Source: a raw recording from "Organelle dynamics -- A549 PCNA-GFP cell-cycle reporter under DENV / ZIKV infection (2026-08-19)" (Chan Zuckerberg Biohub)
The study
Live A549 human lung adenocarcinoma cells, endogenously tagged with PCNA-GFP, were left uninfected (well B2) or infected with Dengue (B3) or Zika (B4) virus at MOI 5, 25 fields per condition, 70,000 cells seeded per well. They were imaged in 3D on a combined label-free and light-sheet microscope to follow the cell-cycle reporter during infection.

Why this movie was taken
It is one Zika field (MOI 5) of that collection, not chosen for what it shows; it may be uneventful. Left: fluorescence, white = PCNA, a reporter of S-phase DNA replication foci. Right: label-free phase of the same field, one plane. No channel reports which cells are infected. 67 frames, 30 min apart, 5 to 38 h after infection; virus was added before filming. 0.227 µm per pixel. Fluorescence is a projection that may not span the cells' whole depth, reduced in size, gamma 0.55, fixed contrast; the brightest parts can saturate. Bleaching, drift and focus are uncorrected. Fields of one well can overlap, so they are not independent replicates.

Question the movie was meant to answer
How do PCNA signal and pattern, cell division, and cell shape and number behave over time in a Zika-exposed culture, compared with uninfected and Dengue-exposed wells?

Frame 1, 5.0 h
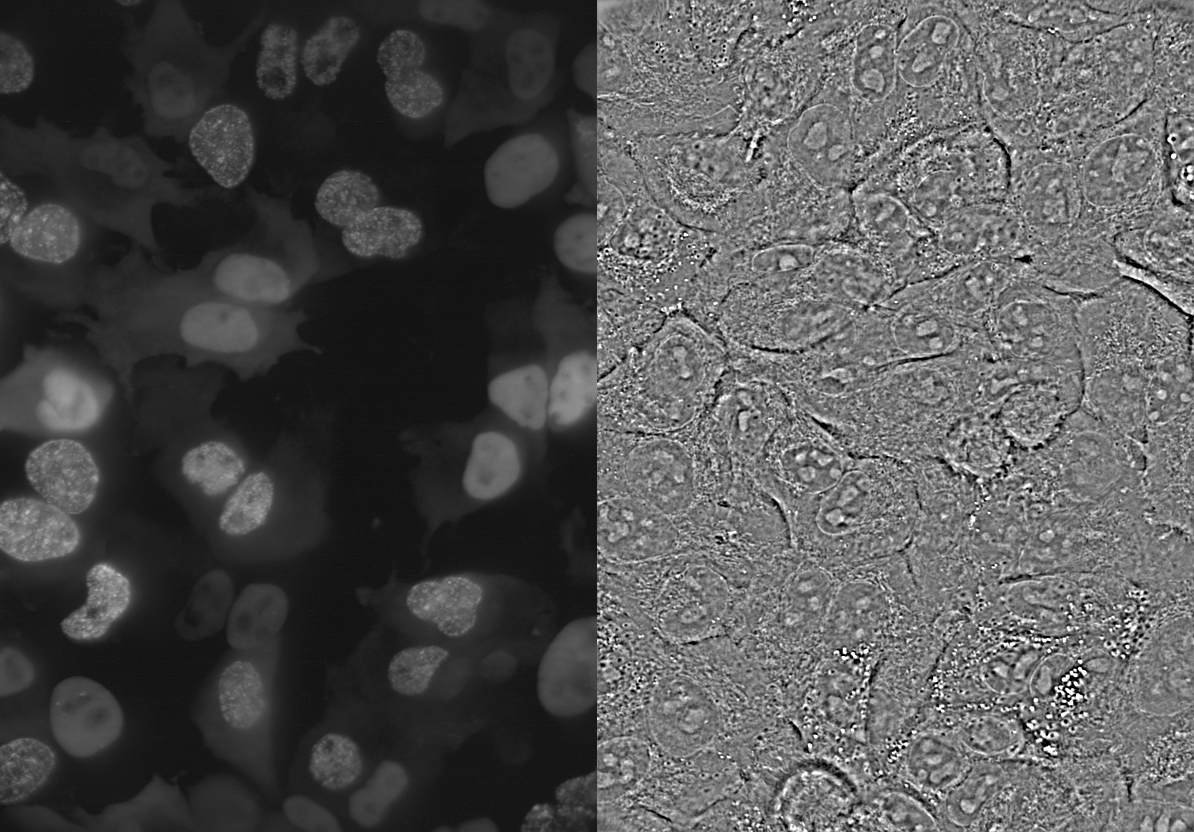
These A549 lung carcinoma cells form a nearly continuous epithelial sheet, and their cell cycle can be read through PCNA. This ring-shaped clamp holds DNA polymerases on the template, so it gathers into foci where replication forks cluster in S phase and disperses through the nucleus in G1 and G2. Zika replicates in the cytoplasm on remodelled ER membranes, and the experiment asks whether exposure alters replication, division or survival.

At 5 h the culture is cycling asynchronously. Roughly half of the clearly labelled nuclei carry many fine PCNA foci, so they are replicating DNA. Others are smooth, with darker nucleoli, and are probably in G1 or G2, which one frame cannot separate. Several neighbouring pairs share a pattern, as expected of sisters still in step, though some could be binucleate cells. Some cells also hold diffuse cytoplasmic PCNA. Phase shows nuclei where PCNA is almost absent, perhaps because those cells express little or no tagged protein.

Most cells are flat and spread, with intact nuclei and nucleoli. A few are rounded, and some contain refractile granules, possibly lipid droplets or vesicles. Neither identifies infection: in other work, flavivirus-induced damage generally comes much later than this.

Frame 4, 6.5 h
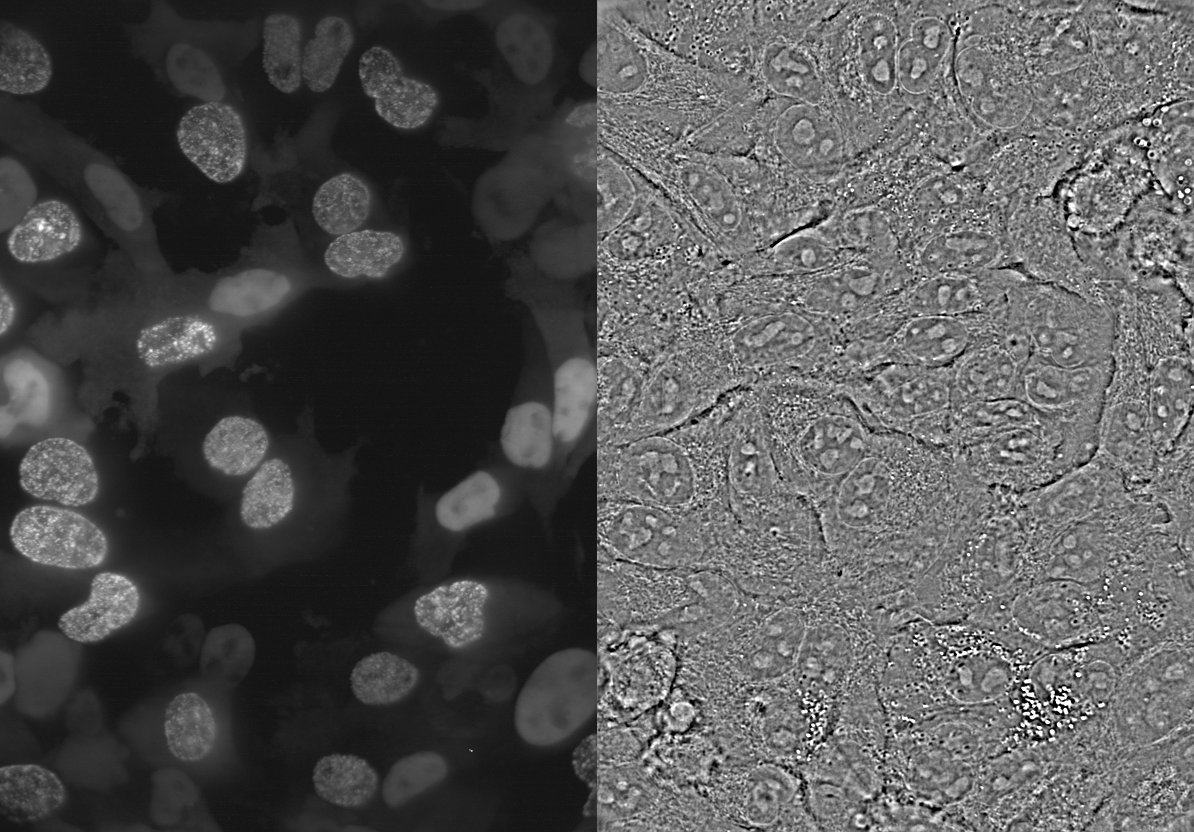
The culture keeps cycling, and the clearest change is in one nucleus near the centre-left. It stayed smooth through 6.0 h, then filled with bright PCNA foci by 6.5 h, so PCNA moved from a diffuse pool onto chromatin within one 30-min step. S-phase entry is the likeliest reading, though such coarse foci are unusual at the onset, and PCNA loading for DNA repair cannot be excluded. Its smooth neighbour did not switch. Most nuclei already replicating kept their foci, as expected of an S phase lasting hours.

Division probably continues too. A rounded, almost PCNA-negative pair seen at 5 h has flattened into cells with clear nuclei and nucleoli, consistent with daughters respreading. On the upper right, a large smooth nucleus, probably G2, gave way to dim, diffuse PCNA as its cell rounded, and two blebbing bodies now lie there, suggesting cytokinesis. Cells rounding at the lower left may be dividing as well. Chromosomes are not resolved, and none of this identifies infection.

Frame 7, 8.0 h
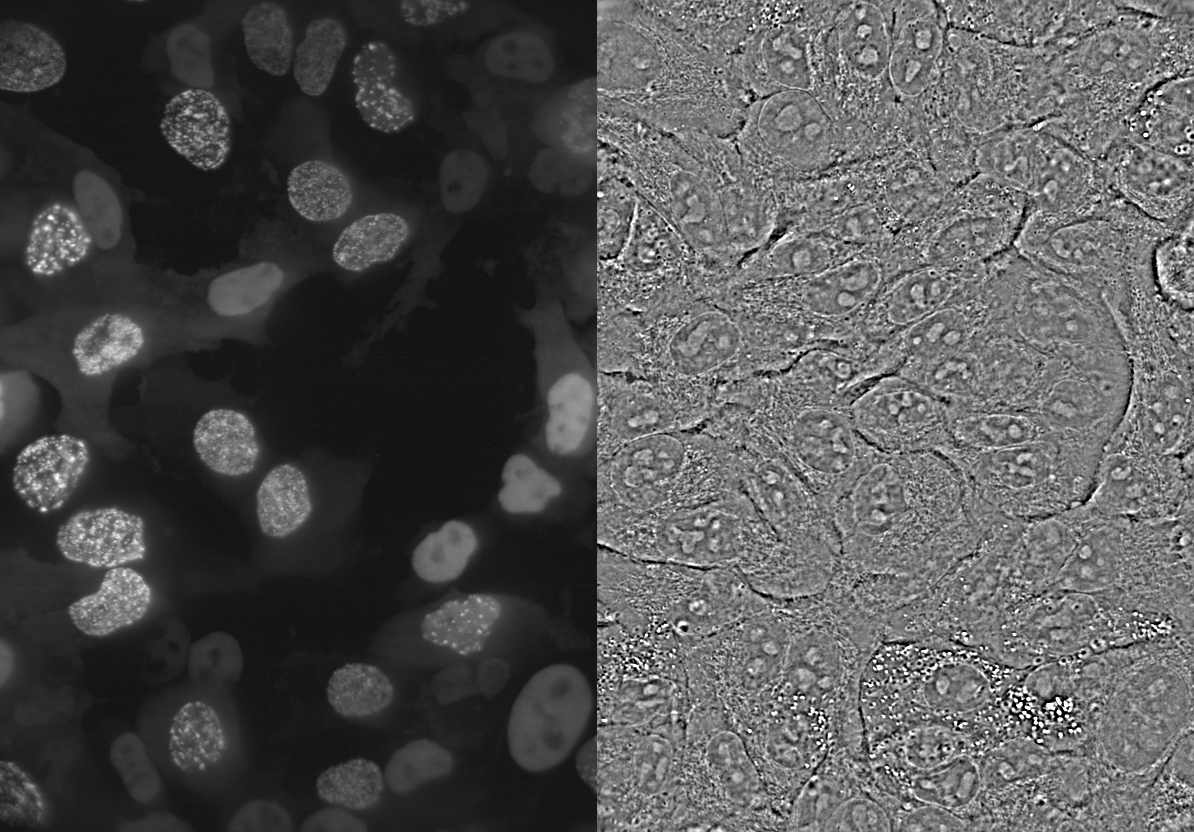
The replicating cells are moving through S phase. Several nuclei on the left and upper side that held many fine PCNA foci now hold fewer, larger ones, the pattern known from other work as forks shift from early-replicating euchromatin to later-replicating heterochromatin. The nucleus at the lower right goes furthest: its foci coarsened by 7.5 h, and by 8.0 h only sparse spots remain over a dimmer, more even nucleoplasm, as expected when PCNA is unloaded near the end of S. Other replicating nuclei keep fine foci, so the culture remains asynchronous.

The centre-left nucleus that switched on at 6.5 h has kept dense foci for 1.5 h, which fits S phase, though it does not exclude repair; its smooth neighbour still has not switched.

At the upper right, the blebbing bodies have flattened into spread cells with intact, PCNA-dim nuclei, which favours completed division over death. The rounded lower-left cells have also given way to flat ones, but daughters cannot be traced confidently. No cytopathic change is evident.

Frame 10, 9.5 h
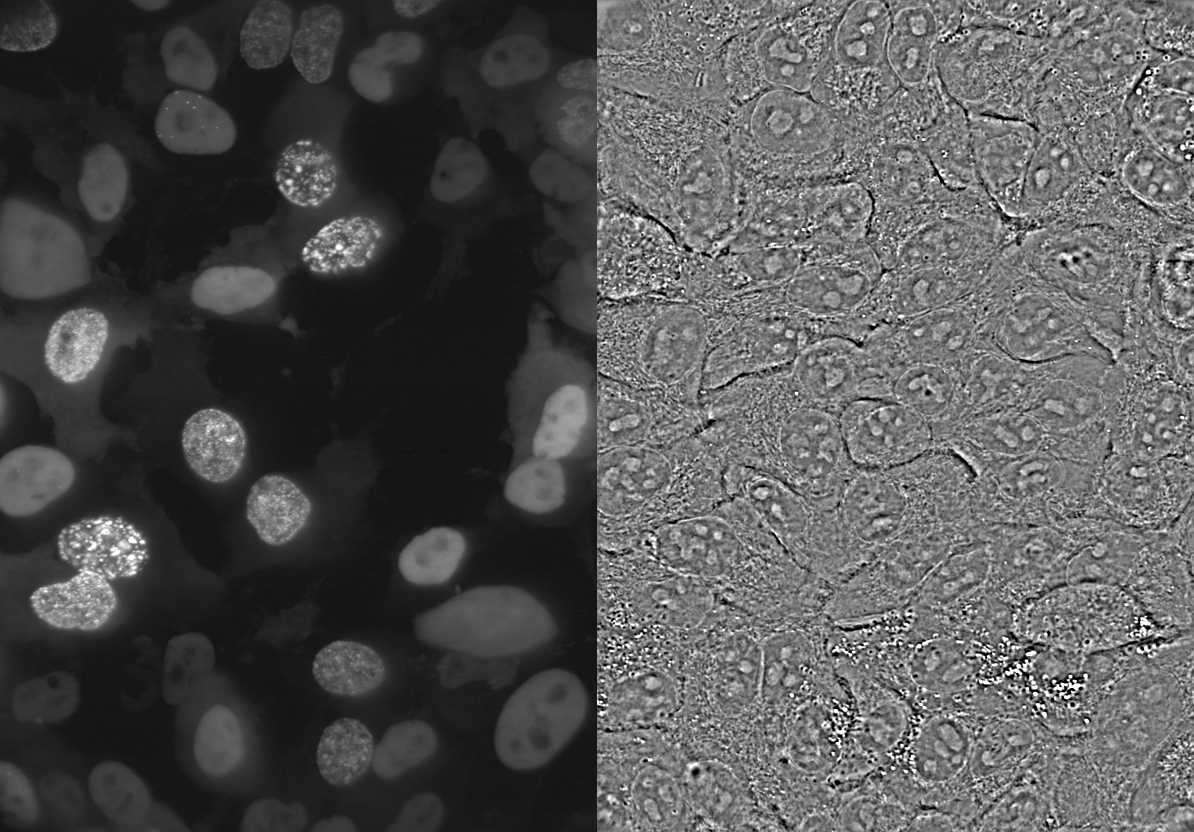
Several cells finish replicating in this interval, and two apparently go straight on into mitosis. PCNA foci thin out and vanish from at least six nuclei, each left smooth or with a few spots, as expected when the last forks finish and clamps are unloaded. In the left-edge nucleus the foci coarsened at 8.5 h, became sparse at 9.0 h and were gone by 9.5 h. The lower-right nucleus, judged near the end of S at 8.0 h, was smooth by 8.5 h, which supports that reading.

By 9.5 h, PCNA in that cell and in one at the upper left has spread through the whole cell body, and phase no longer shows a clear nucleus in either. Nuclear envelope breakdown is the likeliest cause. If so, G2 lasted only about an hour, which is short; chromosomes are unresolved, so a damaged envelope remains possible.

Other nuclei coarsen into a later S pattern. The nucleus that switched on at 6.5 h keeps dense foci after 3 h, which favours S phase over brief repair.

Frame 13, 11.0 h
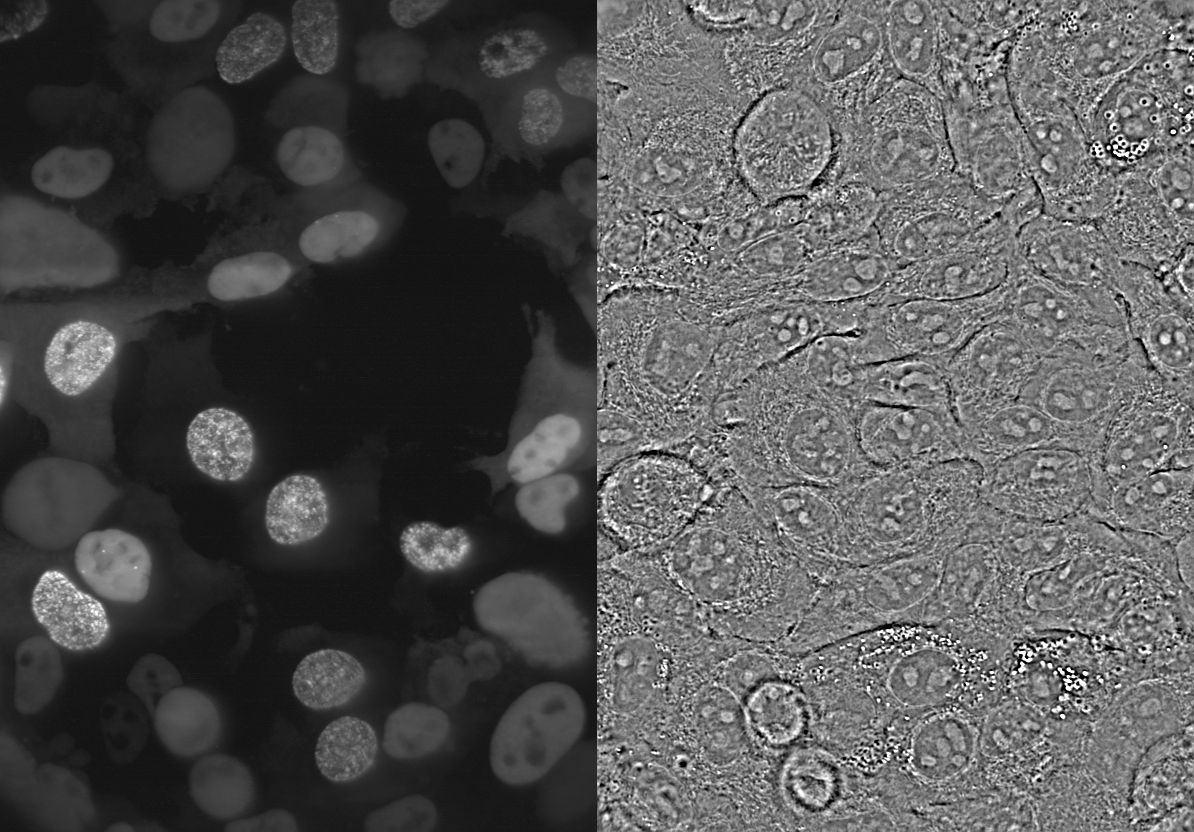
Division is now the dominant event. The two cells whose PCNA had spread through the whole body by 9.5 h each gave paired bodies by 10.0 h, which makes mitosis much likelier than a damaged envelope. Two more cells, at the top and lower left, lost their nuclear PCNA boundary and became pairs by 10.5 and 11.0 h; the lower-left pair is still rounded, while the earlier pairs are respreading. By 11.0 h, another cell at the left edge and one at the upper left have rounded with diffuse PCNA. The upper-left one held its last few foci at 9.5 h, so its G2 also seems short.

Replication ends abruptly in three nuclei: large late-S foci persist at 10.0 h but are gone, or reduced to a few dots, by 10.5 h. One touches a nucleus still densely replicating, so these neighbours are not in step. Smooth nuclei at the upper right and right of centre gain foci by 10.0 and 10.5 h respectively, probably entering S. Zika exposure has not visibly stopped cycling here.

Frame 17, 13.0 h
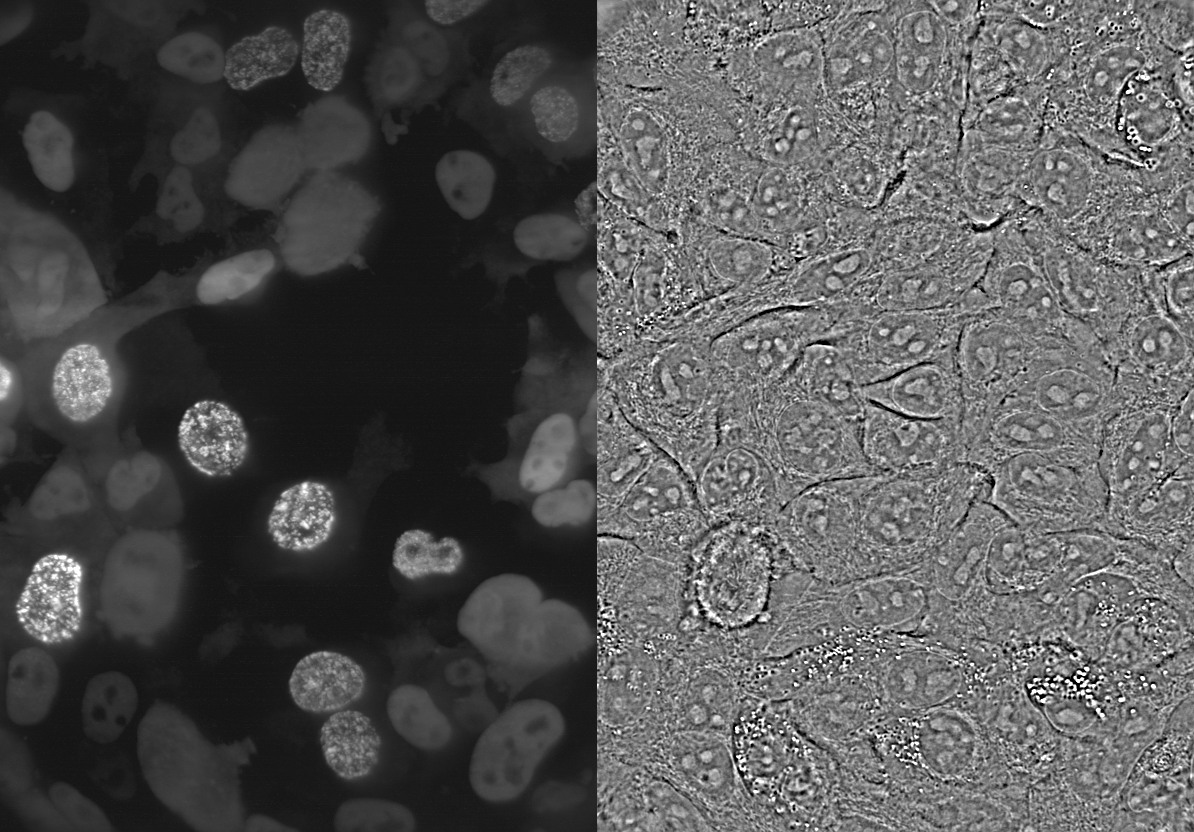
Division is still the main activity, and PCNA now shows the exit from mitosis as well as the entry. The left-edge cell that had rounded by 11.0 h is a pair at 11.5 h. By 12.5 to 13.0 h its daughters have respread around dim nuclei brighter than their cytoplasm, so envelopes have re-formed and PCNA has begun to be imported again. The upper-left rounded cell also divides. Two smooth neighbours near the top lose their nuclear boundaries and round up together by 12.0 h, each with a darker, PCNA-poor bar that is probably its chromosome plate. They then flatten, apparently into three or more bodies, in which no nuclear PCNA has returned by 13.0 h.

On the left, the nucleus whose foci collapsed by 10.5 h loses its last dots by 11.5 h, then PCNA floods the cell by 12.5 h as it rounds. From the collapse this gives a G2 of up to about 2 h, or about 1 h from the last dots.

The lower-left pair fits less well: since 11.5 h it has looked like one elongated, granular body without distinct nuclear PCNA. Overlapping daughters, failed cytokinesis or damage are all possible.

Elsewhere replication advances: two central nuclei coarsen, with foci gathering at the nuclear rim, a mid-to-late S pattern.

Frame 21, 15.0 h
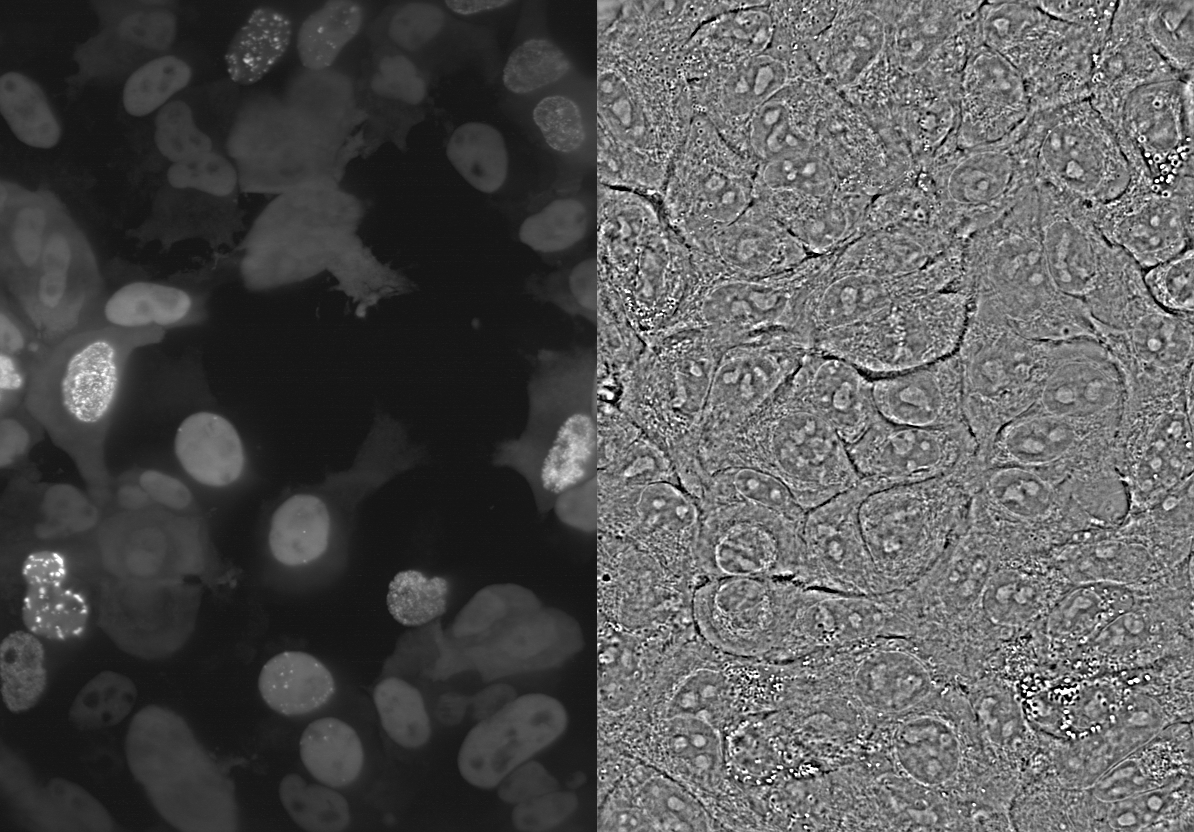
Replication is finishing in a wave. In both central nuclei, and in two touching nuclei near the bottom, PCNA foci first grow fewer and larger, then collapse within a single 30-min step, at 14.0 and 14.5 h in the centre and 14.5 and 15.0 h at the bottom. Each nucleus is left evenly PCNA-positive with a few residual dots, so clamps have probably been unloaded into the soluble pool rather than the protein destroyed. The bottom neighbours finish about 30 min apart, as loosely synchronised sisters would.

The cell on the left tracked into mitosis completes it: two bodies separate by 13.5 h, and faint nuclei reappear as the daughters flatten by 15.0 h. Its neighbour's nucleus pinches into two lobes while still holding late-S foci; this is nuclear deformation rather than mitosis, with cause unknown.

New foci in the lower-left nucleus by 13.5 h and the right-edge nucleus by 14.0 h suggest S-phase entry, so the culture keeps cycling.

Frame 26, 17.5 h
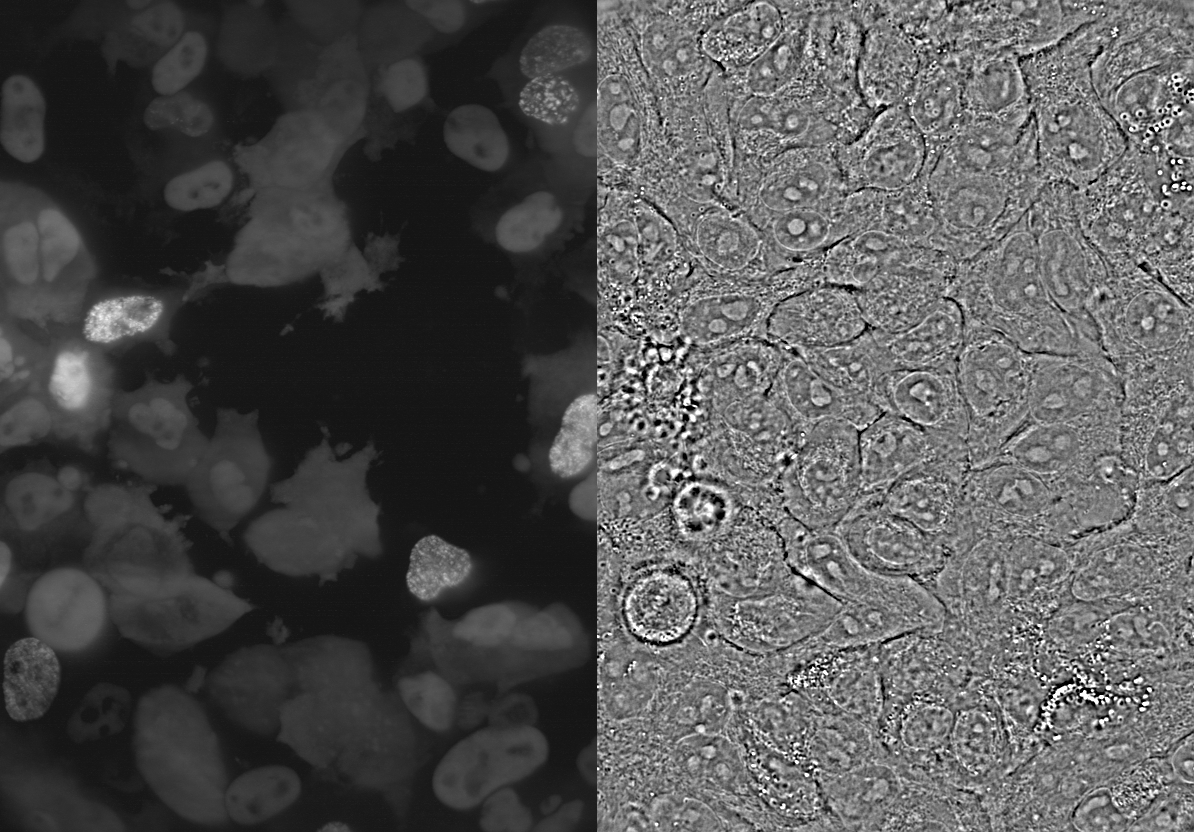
The replication wave becomes a division wave. The two central and two bottom nuclei that had nearly finished S phase by 15.0 h reach mitosis by 16.5 h. PCNA floods one central cell by 16.0 h, and both central cells are pairs by 16.5 h; the bottom cells lose their nuclear boundaries by then and become several bodies. A pair at the top, smooth by 15.5 h, loses its nuclei by 17.0 h. From focus collapse to envelope breakdown took roughly 1.5 to 2 h. Faint nuclei have re-formed in the first central pair by 17.5 h.

The two-lobed nucleus loses its foci by 15.5 h, then PCNA fills a swollen, rounded cell by 17.0 h, so the deformity did not block S-phase completion.

Death also begins. One daughter of the left-edge division seen at 11.5 h is covered by refractile bodies at 15.5 h and reduced to small PCNA fragments by 16.0 to 16.5 h. Then the nucleus that abruptly gained foci at 6.5 h, still densely labelled 10.5 h later, shrinks into a compact bright body by 17.5 h. It probably dies in S phase; stalled forks are possible, but infection cannot be assigned as the cause. Its smooth neighbour, which waited since 5 h, fills with foci by 16.5 h, probably entering S about 10 h later.

